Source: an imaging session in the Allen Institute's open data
# A picture stays new for about two encounters: inhibitory neurons of visual cortex meet eight unfamiliar scenes

Nine minutes into its task, a mouse was shown a picture it had not met before. Six other pictures had already come and gone, and the inhibitory neurons of its visual cortex had begun to settle. About a quarter of them now climbed to a high level of activity and stayed there, while a much smaller group stayed near its floor. When an earlier picture came back 20 seconds later, the large group dropped.

Each of the eight pictures in this session produced that state when it first appeared. The effect had largely gone by a picture's third appearance, typically after about a minute of being flashed, spread over two to ten minutes. The activity of inhibitory neurons in primary visual cortex therefore depended on the animal's history with the particular picture on the screen, and that history was written quickly. An average over the whole hour would hide almost all of it.

## The circuit and the experiment

Inhibitory neurons in the upper cortex fall into a few families. Parvalbumin (PV) cells restrain the cell bodies of excitatory neurons. Somatostatin (SST) cells restrain their dendrites. Cells that make vasoactive intestinal peptide (VIP) mainly inhibit SST cells, which inhibit them in return, so VIP activity can release excitatory neurons from inhibition. Layer 1, at the surface, holds further types that receive input from distant areas.

In this adult male mouse, the calcium indicator jGCaMP8s was targeted to all inhibitory neurons. The families were recorded side by side but cannot be told apart, so every family name attached to a result below is a guess. The account rests on 455 cells in eight planes, from 22 to 292 µm deep, roughly layers 1 to 3. Activity is given as ΔF/F, the percentage by which a cell's fluorescence exceeds its baseline. Differences are in percentage points.

For an hour, a natural picture flashed for a quarter of a second every three quarters of a second. The mouse, free to run on a disc, earned water by licking when the picture changed. Two hundred flashes were omitted. Five minutes of blank screen came before and after the task, and a film ended the session. In this protocol, this is the day on which a trained mouse first meets a new set of pictures.

The mouse caught 91% of changes in the first 45 minutes and only 15% in the last ten. Early on it licked impatiently, and premature licks postpone the next change. The eight pictures therefore made their debuts at scattered times over ten minutes, interleaved with returns of earlier ones. That accident separates the newness of a picture from the newness of the session. An "encounter" below means one unbroken run of flashes of the same picture.

## A quarter of the cells report that a picture is new

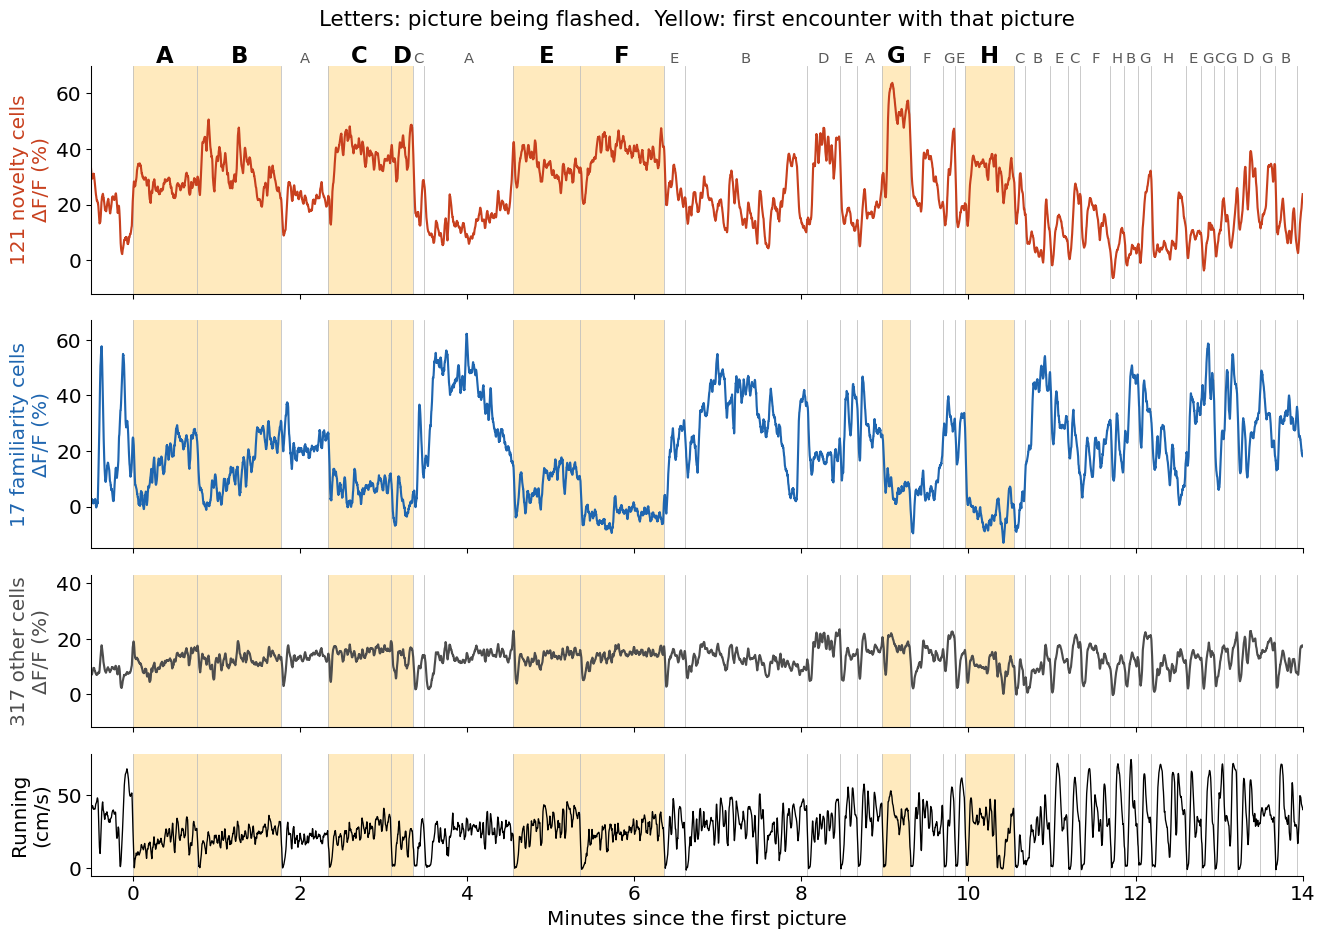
The figure follows the first 14 minutes, with first encounters in yellow. In 121 cells (27%), activity was higher when a picture was new, beyond what picture identity, elapsed time, running and licking could explain. I call them novelty cells. They averaged about 40% ΔF/F early in a first encounter, 26% in the second and 17% in the third, against a settled level of 16%. These values come from cells chosen using only the other seven pictures, and the first encounter exceeded the settled level for all eight. As a group, the cells signalled newness whatever the scene contained.

The mouse ran about half as fast in first encounters as in later ones, so the last two debuts, G and H in the figure, are the clearest test. Between minutes 8 and 11.5, the novelty cells averaged 46% early in these two encounters, with G well above H, and 17% at the same stage for pictures met at least twice before. The mouse ran at 41 cm/s in both cases. Second encounters fell in between, at about 34%. Bleaching or a drifting focus could not switch back and forth with the picture in this way. The effect was also undiminished when the mouse was not licking, and it was nine times larger in the cell bodies than in the surrounding tissue.

Novelty both strengthened the response to each flash and raised activity between flashes. Firing inferred from the calcium signal was 2.2 times the settled level during flashes and 1.7 times in the gaps.

The signal was strongest near the surface. Novelty cells made up 37% of cells in the three planes down to 102 µm and 20% of those below. Their median gain from novelty was 46 points in the top two planes and 13 points from 174 µm down.

Other work found that VIP cells are driven by novel pictures in this task and suppressed by familiar ones, comparing separate sessions (Garrett and colleagues, eLife, 2020). VIP cells are thus the obvious candidates. Yet 16 of the 44 cells in the most superficial plane were novelty cells, which suggests that layer 1 types take part too. In auditory cortex, layer 1 interneurons are known to change their responses with learning (Abs and colleagues, Neuron, 2018).

## Newness wears off within three encounters

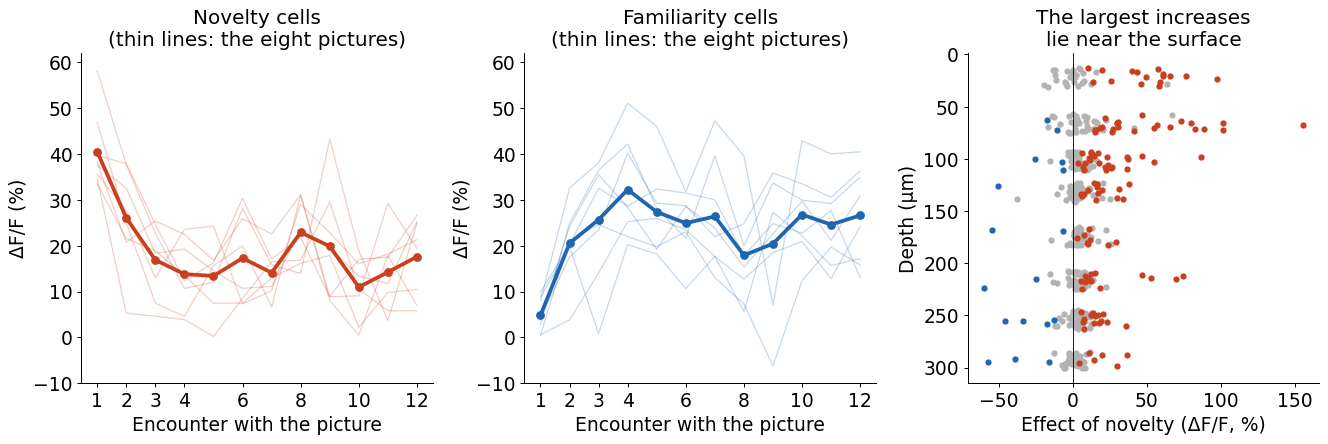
The left and middle panels follow each picture through its first twelve encounters, and the right panel places every cell by depth. A first encounter lasted 21 to 80 flashes. By the start of the third, a picture had typically been flashed about 75 times, which amounts to 19 seconds of actual viewing. The group's extra activity had by then essentially gone.

It faded surprisingly little while the picture stayed on. Novelty cells averaged about 42% near the start of a first encounter and still 37% in its last ten flashes. When the picture returned, between 16 seconds and five minutes later, they resumed at 28%. A fatigued synapse should recover during a rest, but this response came back weaker. Later in the session, long absences restored only a little: pictures unseen for 2.5 to 9 minutes drew about 5 points more activity than pictures seen in the last 40 seconds.

Something therefore holds a trace of each picture across minutes and across intervening pictures. The likely mechanism is a lasting change in synapses that are specific to the picture, upstream of these broadly responsive cells. The session cannot say whether the trace lies in visual cortex or elsewhere. Nor can it say whether the trace grows with flashes, encounters or time since the debut, because all three describe the decline about equally well.

## A few cells do the opposite

Seventeen cells (4%) were held down by new pictures. These familiarity cells averaged 5% ΔF/F in first encounters, about 20% in second encounters and 25% thereafter, and again all eight pictures showed the effect. Their raw fluorescence fell while the tissue around them brightened, which argues against stray light. They showed no clear preference for depth: twelve lay at 132 µm or deeper, as did 62% of all cells.

They are visual cells. Fifteen were excited by flashes, and fifteen became quieter when the task gave way to a blank screen. They also opposed the novelty cells long after the debuts. From minute 15 on, with pictures and behaviour accounted for, the two groups fluctuated in opposite directions (correlation −0.40). They did so on the final blank screen too (−0.59), although not on the opening one (0.03).

This resembles the mutual antagonism of VIP and SST cells (Millman and colleagues, eLife, 2020). SST cells in layer 4 are known to become more active as a grating grows familiar over days (Hayden and colleagues, Journal of Neuroscience, 2021). My guess is that the familiarity cells are SST cells, suppressed by VIP cells while a picture is new. The VIP–SST circuit can enable plasticity in adult visual cortex (Fu and colleagues, eLife, 2015), so a new picture may briefly lift inhibition from the dendrites that need to learn it. Neither connections nor excitatory cells were measured here.

Arousal remains a serious alternative route. Later in the task, the largest unexplained fluctuation shared across the population fell most heavily on the cells most affected by novelty (rank correlation 0.66). It rarely took them as high: only 2% of comparable later flashes reached the average first-encounter level. Novelty may thus act through a general alerting input that other events also use. No pupil measurement was available to test this. Even so, whatever triggers the alert must distinguish new pictures from old ones.

## A response to empty gaps grows over twenty minutes

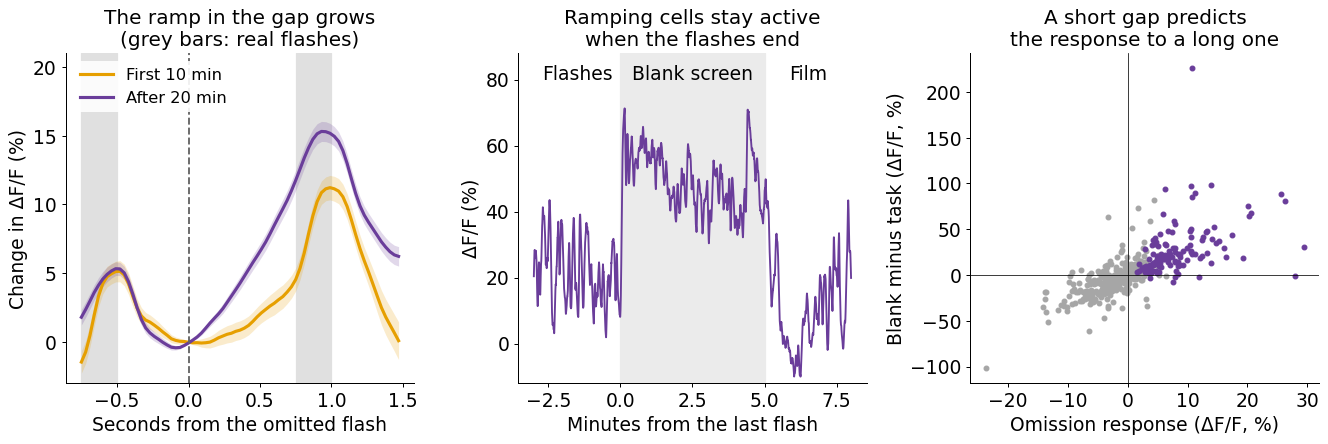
When a flash was omitted, 129 cells (28%) ramped upward through the gap. They formed 59% of the cells at 66 µm, only 8% at 174 µm, and 29% in the deepest plane. The ramp also appeared when the mouse stood still.

It was weak at first. It measured 3.3 points in the first ten minutes, 7.0 in the next ten and 9.3 for the rest of the task (left panel). The same cells' rise after the onset of a real flash shrank from 4.8 to 3.1 points, so they had not simply become easier to see. Garrett and colleagues found omission ramps in VIP cells with familiar pictures and little such activity with novel ones. Here, a shift in that direction took place within the first session.

The ramp is not just the novelty signal in another form. Only 43 cells showed both, against 34 expected by chance. Its growth also followed time in the session at least as well as experience with the particular picture, so a slow change in the animal's state could contribute.

It is tempting to read the ramp as an error signal for a missing flash, but the end of the task argues for something simpler. When the flashes stopped for good, the ramping cells rose from 22% to 49% ΔF/F. They were still at 48% in the fifth minute of blank screen, and fell when the film began (middle panel). Across all cells, the response to one omitted flash predicted the response to the long blank (rank correlation 0.80, right panel), and did so almost as well with the mouse stationary (0.73).

The probable mechanism is release. The cells' inferred firing sank to its lowest about 0.4 seconds after each flash began and then climbed, as if each picture recruited inhibition onto them and an omission gave them longer to escape it. A fixed liking for blank screens is not the whole story, however, because they reached only 23% on the blank before the task. The hour had changed either their drive or the state of the mouse.

## The previous flash shapes the next response

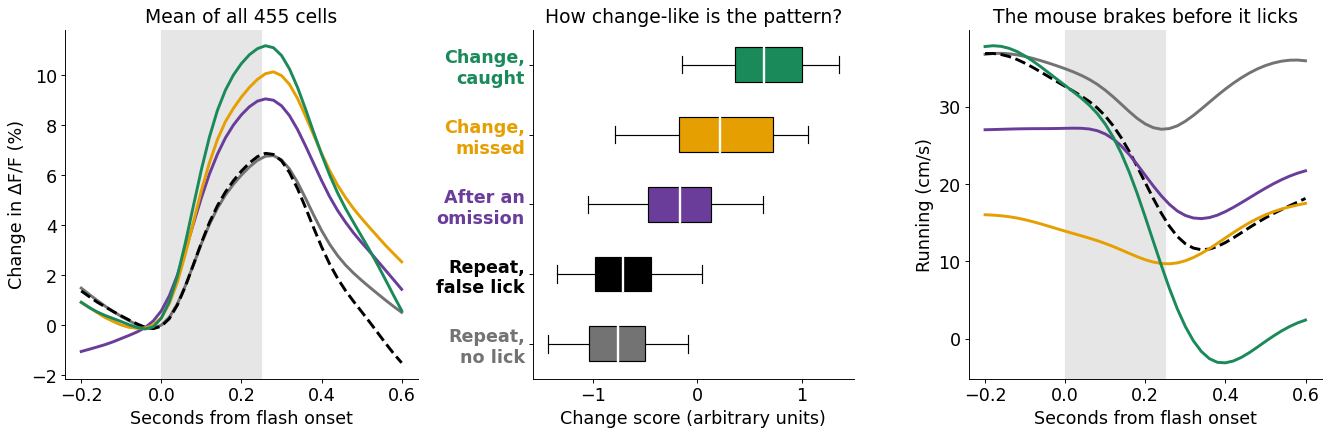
A changed picture evoked a rise 73% larger than a repeat of that same picture (left panel, with colours as named in the middle one). The increase in ΔF/F was reliable in 217 cells, and no cell showed a reliable decrease. In inferred firing, which discounts calcium left over from the previous flash, the advantage was a more modest 28%, and a few dozen cells fell instead, mainly on changes that the mouse caught. The likely mechanism is short-term adaptation, since a changed picture arrives through rested inputs.

This brief boost is largely separate from novelty. It persisted throughout the hour, and its size in a cell said little about that cell's novelty effect (rank correlation 0.17). The population carries two memories, one of what was shown a moment ago and one of what has been shown before in the session.

A pause did less than a change. The rise to an unchanged picture looked 50% larger after an omission, but by then calcium from the last flash had stopped falling and the ramping cells were already climbing. Allowing for these trends removed nearly all of that advantage, while the boost from a change remained at 60%. Inferred firing was about 30% higher after an omission, so some recovery during the pause is still possible.

The mouse nonetheless seemed to confuse the two events. It began licking after 49% of flashes that followed an omission, against 13% of ordinary repeats and 3% of the omissions themselves. These cells do not obviously explain the mistake, because the size of the change-like pattern on a given post-omission flash barely predicted whether it licked.

## The cells register changes that the mouse ignores

The mouse missed 57 changes, 45 of them in the last quarter of an hour, when it also ran much less. The inhibitory population still registered them, with a boost over repeats of 71%, against 74% for caught changes. In inferred firing, the boost was even larger for missed changes (44% against 20%). The pattern across cells was somewhat less distinct (middle panel). On a scale where 0.5 is chance and 1 is perfect, it separated changes from repeats at 0.97 when they were caught and 0.90 when they were missed.

False licks showed the converse. A repeat that provoked a lick looked hardly more like a change than one that did not, scoring 0.54 on the same scale. Activity just before a flash did forecast a false lick (0.67). But running, the picture and recent history forecast it better (0.75), and adding the cells left that figure unchanged. Activity during the flash added only slightly to what the animal's movements already revealed.

Those movements were telling. The mouse slowed by about 7 cm/s at an ordinary flash but by only 2 when the flash was omitted, so its braking was mostly a reaction to the picture. It braked much harder when about to lick (right panel). Correct licks came at a median of 0.48 seconds. Afterwards, 333 cells dipped and mean activity halved. This dip probably owes much to stopping, because it was absent on the 17 catches made when the mouse was already slow. Both lapses and impulsive licks may arise beyond these cells, where visual evidence meets motivation.

## Very few cells respond to nothing

Flashes excited 409 cells (90%), with the population signal rising about 50 milliseconds after onset, and 212 cells responded to all eight pictures. Thirteen more were only suppressed. Light from the surrounding tissue may inflate these counts: subtracting it in full leaves about three quarters of the cells excited, and about a quarter responding to all eight. Despite this breadth, the pattern across cells identified the picture on 86% of single flashes, where chance is about one in eight. Broad tuning is expected if each inhibitory cell pools many differently tuned excitatory neighbours.

Thirty-three cells had no reliable response to repeated flashes, and 22 of them lay in the top three planes. Most were far from idle: 21 were ramping cells, novelty cells or both. Only six cells, about 1%, responded to none of the flashes, changes, omissions, novelty or film. All six were weakly to moderately more active during running. Superficial cells that look unresponsive may mostly be listening to slower inputs about context and state. Cells that never fired would have been hard to detect, so true silence is probably undercounted.

## What this session adds

In this one mouse, a new picture shifted activity toward a large group of inhibitory cells, strongest near the surface, and away from a small, scattered one. The shift faded separately for each picture within three encounters, while a response to gaps built up over some twenty minutes. The cell identities, the site of the memory and the role in learning remain guesses. The timing was measured, and it shows that most of this "novel" session was spent viewing pictures to which the fast signal had already faded. No long-familiar pictures were shown for comparison, so the settled level need not be the final one. Differences between whole novel and familiar sessions, reported in other work, may rest on a second, slower process.

